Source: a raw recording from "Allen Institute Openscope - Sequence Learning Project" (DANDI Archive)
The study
Head-fixed mice on a running wheel passively watch three 2 s greyscale natural movie clips (A, B, C) while two-photon microscopy images four visual cortical areas at two depths each. Random-order sessions come before and after training sessions with the fixed order A-B-C. The study asks whether cortical neurons come to predict a learned sequence, and whether this is common to several areas.

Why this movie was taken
It is one excerpt of many, not chosen for what it shows, from a training session (repeats 52-62 of 500, about 5 min in; 2 earlier training sessions on record). Awake female mouse 703102, 141 days old, Cux2-CreERT2;Camk2a-tTA;Ai93; posteromedial visual cortex (PM), 177 µm deep. GCaMP6f in upper-layer excitatory neurons brightens when a cell fires. Left: fluorescence, fixed contrast. Right: the same field as dF/F against each pixel's median in this clip, black 0% to white +55%; flickering speckle is noise. 142 frames over 59.32 s, about 0.42 s apart, each averaging 4 raw frames, so fast timing is blurred. Pixels 1.17 µm. Clips run back to back: A starts at 0.7 s, B at 2.7 s, C at 4.7 s, repeating about every 6 s; C is already on at 0 s. Recorded running speed is 0 throughout. Motion-corrected by the authors, cropped, shrunk and smoothed; a cell active most of the time may look dark on the right.

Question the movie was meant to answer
Which cells, if any, change in brightness, when, and does any change relate consistently to clip A, B or C?

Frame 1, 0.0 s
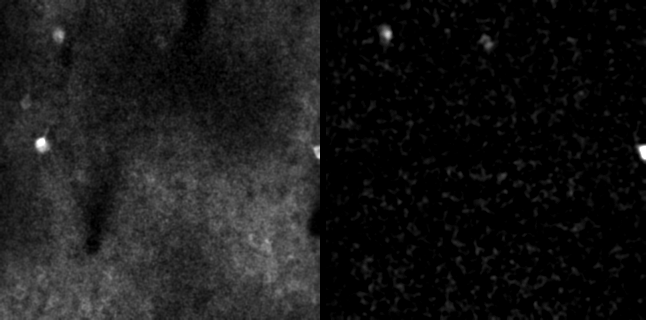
Upper-layer excitatory neurons of PM, a higher visual area, sit here in a felt of dendrites and axons crossed by blood vessels, which show as dark unlabelled gaps. Each neuron integrates feedforward visual input, largely from V1, with local recurrent and feedback signals. When it spikes, calcium enters through voltage-gated channels and binds GCaMP6f, which brightens within tens of milliseconds and fades over several hundred, so one bright frame reports recent firing rather than a spike time. In other work, upper-layer firing is sparse, and most cells are silent at any moment. The experiment asks whether a cell's firing is tied to A, B or C, and, across sessions, whether training on the fixed order makes responses predictive.

Now, late in clip C with the mouse stationary, few cells are active. A neuron cut by the right edge is far above its own median, so it has probably just fired a burst. A neuron at the upper left is moderately raised, and a fainter one at top centre weakly so. The brightest soma, at mid-left with a thin process, shows no dF/F: it is at its usual level, either tonically active or simply rich in indicator, perhaps an unhealthy overexpressing cell. One frame cannot link any of this to clip C.

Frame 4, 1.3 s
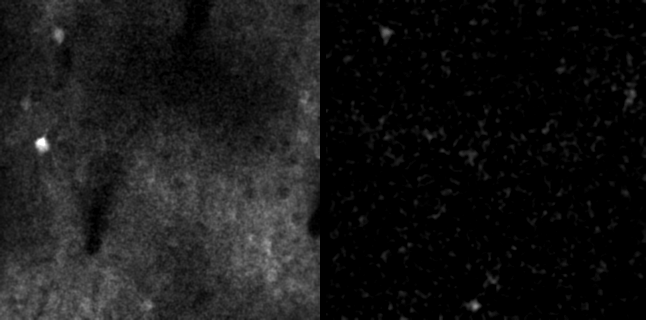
The right-edge neuron has stopped firing and is clearing its calcium: it dims steadily through 0.4 and 0.8 s and is at its baseline by 1.3 s. This stepwise fall over about a second fits calcium being pumped out of the cytoplasm and released from GCaMP6f, and it supports the earlier guess of a burst at or before 0 s, during clip C. The upper-left neuron fades to a weak, lingering elevation.

As clip A replaces C at 0.7 s, a different neuron, at lower right, brightens in the 0.8 s frame as a soma-sized ring, the shape expected of an indicator excluded from the nucleus, and is gone by 1.3 s. It probably fired only a few spikes. A small cell at left rises weakly in that same frame, and one at the bottom is weakly up at 1.3 s.

The timing allows a response to A's onset, but one presentation cannot separate this from spontaneous firing.

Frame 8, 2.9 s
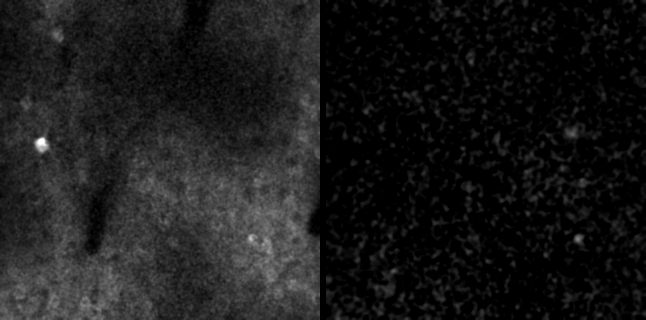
Different neurons take brief turns firing through the second half of clip A, rather than the population rising together. The bottom neuron stays weakly raised through 1.7 s and is back at baseline by 2.1 s. At 2.1 s a central neuron, silent one frame earlier, lights up as a sharp ring and reaches the top of the dF/F scale, while a neighbour above and to its right rises less. By 2.5 s the central neuron has lost most of its signal, faster than the right-edge neuron did earlier, so it probably fired one short burst. Two neurons further right are now raised, and by 2.9 s only the lower of them is clearly still so, weakly.

Such staggered firing would fit cells tuned to different moments of the clip, but also spontaneous activity; anticipation of B cannot be judged from one pass. B began at 2.7 s, and the field is nearly quiet at 2.9 s, with one faint new rise at right and no broad onset response.

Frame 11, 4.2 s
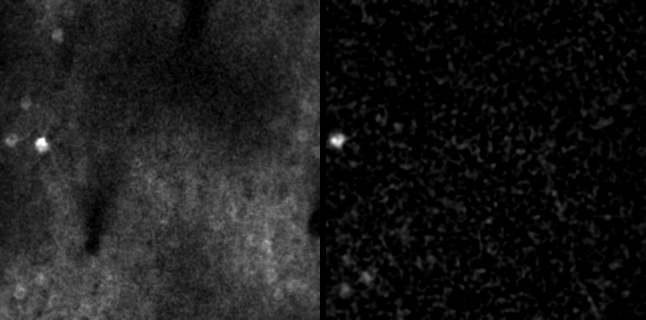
Sparse, one-at-a-time firing continues through clip B, until one neuron fires strongly about 1.5 s into it. By 3.4 s the lower-right neuron has returned to baseline and a different small cell in that region is weakly up. At 3.8 s a neighbouring soma shows a faint ring, gone by 4.2 s, so each probably fired very few spikes.

At 4.2 s a neuron at the left edge, silent one frame earlier, jumps to near the top of the dF/F scale, which suggests a short burst within the last few tenths of a second. Two neurons at lower left rise weakly with it, perhaps through shared input or by coincidence. The brightest soma close by does not change, so this activity is specific to its neighbour rather than a local rise in neuropil.

The timing would fit tuning to a late scene in B, but also spontaneous firing; the next B, from about 8.7 s, is the first test.

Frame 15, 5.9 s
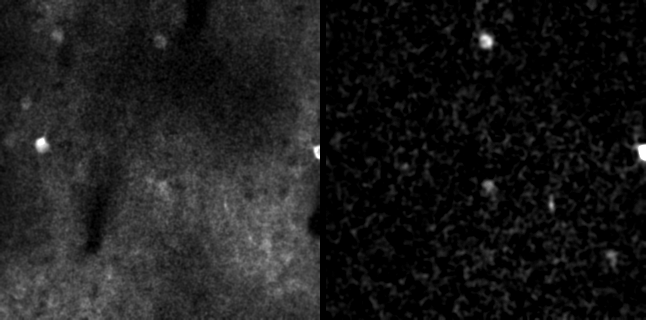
The right-edge neuron fires again during clip C, the first hint of clip-linked activity here. It is at baseline at 5.0 s, far above its median by 5.5 s, about 0.8 s into C, and still strongly raised at 5.9 s. It was also bright at 0 s, at nearly the same point in the previous C. Two matching passes suggest tuning to a mid-clip scene in C, but chance remains possible; the next C, from about 10.8 s, tests it.

Other neurons fire in turn. The left-edge cell peaks at 4.6 s and has faded to a weak remnant by 5.9 s, so its activity began in B and decayed into C. Two neighbours near the right edge rise around the B-to-C change and are fading by 5.5 s. A central neuron starts to rise at 5.0 s, peaks at 5.5 s, about 0.8 s into C, and is still raised at 5.9 s, so it fired for several tenths of a second rather than once. A neuron at top centre lags it, climbing to a bright ring at 5.9 s. It sits where a cell was weakly raised at 0 s, making it a second, weaker candidate.

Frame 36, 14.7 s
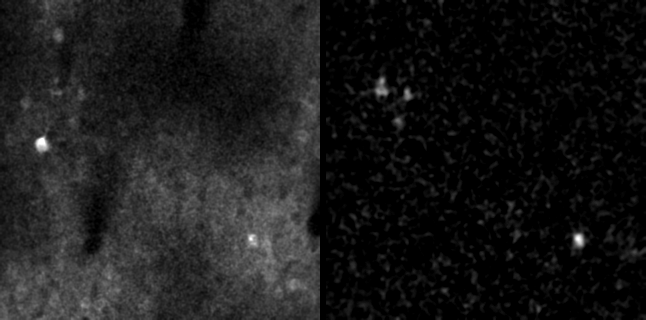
Several neurons now return at the same moment of a clip, and C has the clearest case. A central neuron bursts at 11.4 s, about 0.7 s into C, as it did at 5.5 s, and fades through 11.8 s. The top-centre neuron follows it, raised at 11.8 s and at baseline by 12.2 s, as at 5.9 s and weakly at 0 s. This fixed order is what drive by successive C scenes would produce. The right-edge neuron shows almost no signal from 10.9 to 12.6 s, so its earlier match was either chance or an unreliable response.

Clip A gains candidates too. The central neuron that burst at 2.1 s rises again at 8.0 s and more weakly at 14.3 s, each time about 1.3–1.6 s into A. A lower-right neuron goes off the top of the dF/F scale at 6.7 and 12.6 s, around the switch from C to A, where it fired less strongly at 0.8 s.

In B, a lower-right neuron lights up as a ring at 9.7 s, 1 s into the clip, where a faint ring appeared at 3.8 s. The left-edge neuron stays silent through late B, failing this test. Several scattered neurons are active together at 10.9 s, just after C began, perhaps from shared input. One of them, at the top edge, also fired at 8.4–8.8 s across the A-to-B change, so it is not clip-specific. At 14.7 s another lower-right neuron and an upper-left cluster light up as A gives way to B; the 8.8 s transition lacked this pattern.

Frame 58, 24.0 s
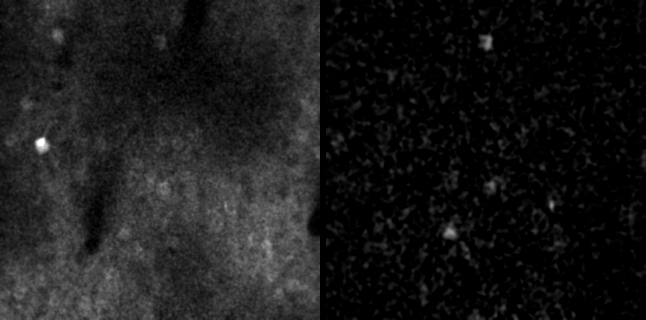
Neighbouring lower-right neurons now fire in a fixed order in B. The lower one is off the top of the dF/F scale at 16.0 and 21.9 s, about 1.2 s into B, following its smaller burst at 9.7 s, and its neighbour above and to the right takes over one frame later, at 16.4 and 22.3 s. A third neuron, partly overlapping the lower one, lights up at 17.2 and 23.1 s, about 0.4 s into C. The left-edge neuron returns late in B at 16.4 and 22.3 s, so its silence at 10.1 s was a skipped pass in a B-linked cell. A lower-left neuron bursts with it at 22.3 s.

In C, the central and top-centre neurons rise together at 23.6 s, about 0.9 s into the clip, and the right-edge neuron joins them. In the C before, from 16.8 s, the central cell gave at most a faint signal and the top-centre cell none, so both responses failed in that pass.

During that failed pass the brightest soma fires strongly from 17.7 s, lighting its processes, then clears over about two and a half seconds. It can therefore still signal, which weakens the earlier suggestion of an unhealthy cell; one event ties it to no clip.

The late-A central neuron rings at 20.2 s, its fourth A in a row, and the C-to-A neuron fires at 18.9 s, also its fourth. Several neurons rise together at 22.7 s as B gives way to C, but mostly different ones from 10.9 s, so they are not a fixed onset group. The 14.7 s pattern is absent around 21 s, just after B's next onset.

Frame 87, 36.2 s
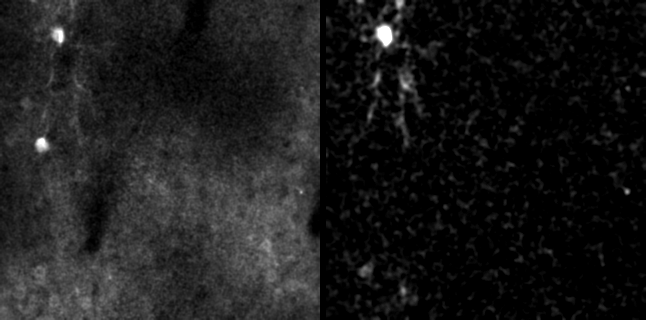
The upper-left neuron fires an intense burst midway through C. It is silent at 35.3 s, but at 35.8 s, about 1 s into C, its soma is off the top of the dF/F scale and branching processes light up with it, still lit at 36.2 s. These are probably dendrites filled with calcium by back-propagating spikes; the rest of the field stays in register. The cell was moderately raised near this point in C at 0 s and weakly near 18 s but silent at 24.0 and 30.3 s, so it does not follow C reliably.

The usual C cells repeat once and then fail. The central neuron bursts at 29.4 s and the top-centre neuron follows at 29.9 s, yet in the C from 34.8 s the top-centre cell is silent and the central site only faint. The lower-right B pair likewise fires in order at 27.8 and 28.2 s, then is nearly absent near 34 s. The neuron overlapping the lower one still signals just after C begins, strongly at 29.0 s and faintly at 35.3 s. The left-edge neuron fires late in both Bs, at 28.6 and 34.5 s, so the second pass did not silence every clip-linked cell. As near 17 s, the failed C responses coincide with a burst that lights another cell's dendrites, perhaps through a change in brain state, though two coincidences prove little.

In A, a neuron near the right edge fires strongly at 25.2 s, 0.4 s in, as at 7.2 and 19.4 s, an early-A candidate. The C-to-A neuron skips 24.8 s and fires strongly at 30.7–31.1 s; the late-A neuron is silent at 26.5 s and faint at 32.0 s.

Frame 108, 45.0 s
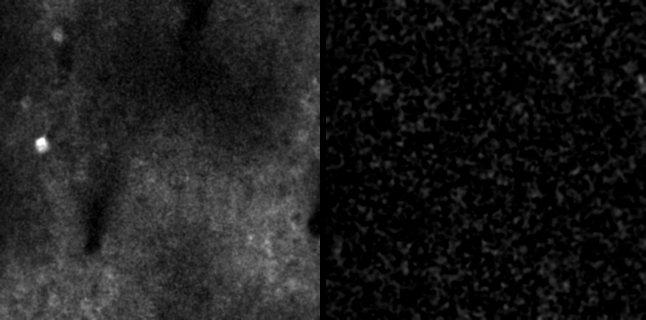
B and C again drive their own sets of neurons. Late in B the left-edge neuron, silent at 40.0 s, is raised at 40.4 s, about 1.6 s in, as at 4.2, 16.4, 22.3, 28.6 and 34.5 s. Lower-left neurons fire with it, one now very strongly, suggesting shared late-B drive. The lower-right pair, nearly absent in the last B, returns in its usual order, the lower cell peaking at 40.0 s and its neighbour at 40.4 s, probably through offset tuning or local excitation.

In C, the central neuron goes off the top of the dF/F scale at 41.2 s and stays there at 41.7 s before fading by 42.1 s. The top-centre neuron peaks at 41.7 s, about 0.9 s into C, and is back at baseline by 42.9 s. The right-edge neuron also fires strongly at 41.7 s, as at 0, 5.9 and 23.6 s, which revives it as an occasional C cell.

In A the responses are weaker. The late-A central neuron gives a faint signal at 37.9 s and a weak ring at 44.2 s, about 1.5 s into A; its position matches the rings at 2.1 and 20.2 s, so it is very probably the same cell. The early-A neuron near the right edge is silent at 37.0 s and weakly up at 43.3 s.

The upper-left neuron's dendrites clear by about 37 s, but its soma fades over roughly four seconds, longer than after the brief bursts elsewhere, so it probably kept firing or took on a large calcium load. It does not repeat the burst at 42.1 s. By 45.0 s, just into B, the field is nearly quiet, again without a broad onset response.

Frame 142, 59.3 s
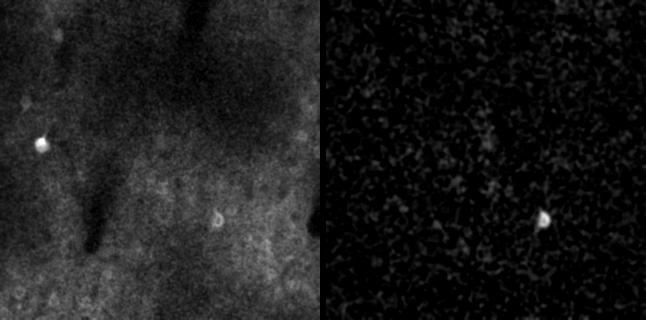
Clip-linked firing continues to the end, and by now many neurons have matched their earlier moments over several passes. In C, the central neuron bursts at 47.5 and 53.4 s, about 0.6 s in, and the top-centre neuron is raised at 47.5–47.9 s and peaks at 53.9 s. A different central neuron bursts just before them at 53.0 s. The ring-shaped lower-right neuron marks early C at 47.1, 53.4 and 59.3 s. At 59.3 s the central site is only faintly up, but the movie ends 0.5 s into C, before that cell usually peaks.

In B, the lower-right pair fires in order at 51.7 and 52.2 s and again at 58.1 and 58.5 s. At 46.3 s the upper neighbour fires strongly while the lower one is silent, so it does not need the lower cell's burst. The lower cell's fall within one frame at 58.5 s fits rapid clearing after a short burst. A lower-left neuron bursts with the upper one at 46.3 and 52.2 s, while the left-edge neuron gives only weak late-B signals.

In A, the late-A central neuron rings at 50.1 s and again at 56.0 s, fading by 56.4 s. The early-A neuron near the right edge is strong at 49.2 s, with a companion that also joined it at 25.2 s, but nearly silent at 55.1 s. The C-to-A neuron is silent at 48.8 s.

Responses are therefore sparse and variable in strength but repeatable in time. For the steadiest cells chance is now unlikely, though nothing in this fixed order isolates prediction from visual drive.

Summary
Upper-layer PM neurons integrate visual, recurrent and feedback input, and spikes admit calcium that brightens GCaMP6f. In this stationary mouse activity stayed sparse: single cells or small groups fired and cleared, mostly within a second or two. Yet much of it was tied to the clips. About a quarter of some 95 active sites kept to one phase of the six-second cycle far better than time-shuffled passes would.

The cells form a relay. In A, a neuron near the right edge fires about 0.4 s in (five of ten passes) and a central neuron at 1.3–1.6 s (seven of ten). In B, a lower-right neuron fires at about 1–1.3 s and its upper-right neighbour at 1.5–1.8 s (each strongly in seven of ten), with left-edge (six) and lower-left (four) neurons late in the clip. In C, a ring-shaped neuron overlapping the lower B cell signals at 0.2–0.7 s (all ten, sometimes faintly). A second central neuron follows at 0.4–0.9 s and a top-centre neuron at 0.9–1.2 s (each clearly in seven of nine complete passes). A further lower-right neuron marks the switch from C to A (six of ten).

The upper-left neuron's strongest burst, with its processes lit from 35.8 s, and the brightest soma's event at 17.7 s followed no clip. The field as a whole brightens by a few per cent as B begins, but vessel lumens brighten too, so this cannot be read simply as neural.

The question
Yes: individual neurons follow A, B or C. The best cases are the central and top-centre cells for C, the lower-right pair for B and the central late-A cell for A. The second central neuron never rose clearly outside C. The right-edge neuron is an occasional C cell. Responses vary in strength and are sometimes skipped. This fits other work, in which most mouse visual cortical neurons are tuned to moments of a movie [PMC10619982] and V1 movie responses are sparse episodes, fixed in time but changing in gain across weeks [PMC8397750].

Within this movie, order and timing are fixed, so visual drive cannot be separated from position in the sequence. A random-order recording of the same field a week later helps. There, neurons at matching positions kept their clip: the C cells fired in seven or eight of nine Cs, including after a grey screen, and hardly at all for A, B or grey; the lower B cell fired in all three complete Bs. This favours scene drive over dependence on the learned order. What training changed still needs the sessions before it.

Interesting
1. The lower-right B cells and the C ring neuron fire in order, yet separately. The upper B cell fires strongly at 46.3 s with the lower one silent, and the C cell still signals at 35.3 and 47.1 s after the lower B cell fails. This argues against a chain in which each burst triggers the next, and favours separate scene preferences. Fairly sure, though the lower B and C cells overlap, so some signal may be shared. Holographic stimulation or silencing of one cell would test it.

2. The central and top-centre C cells fail together, in the passes from 16.8 and 34.8 s, and each time another neuron fires a burst that lights its processes. A shift in arousal or gaze could do both; running cannot, and the field stayed in register. Only two coincidences, so a guess. Pupil and eye tracking across all 500 repeats would decide.

3. The upper-left cluster at 14.7 s lies beside, not on, the branches lit at 35.8–36.2 s. Its brightest spot returns at 38.7 and 56.8 s, each time as A gives way to B, without a new burst from the upper-left soma. It is therefore more likely another cell cut by the focal plane, weakly linked to the end of A, than that neuron's dendrite. Low to moderate confidence. A z-stack with a structural marker would show which cell it is.

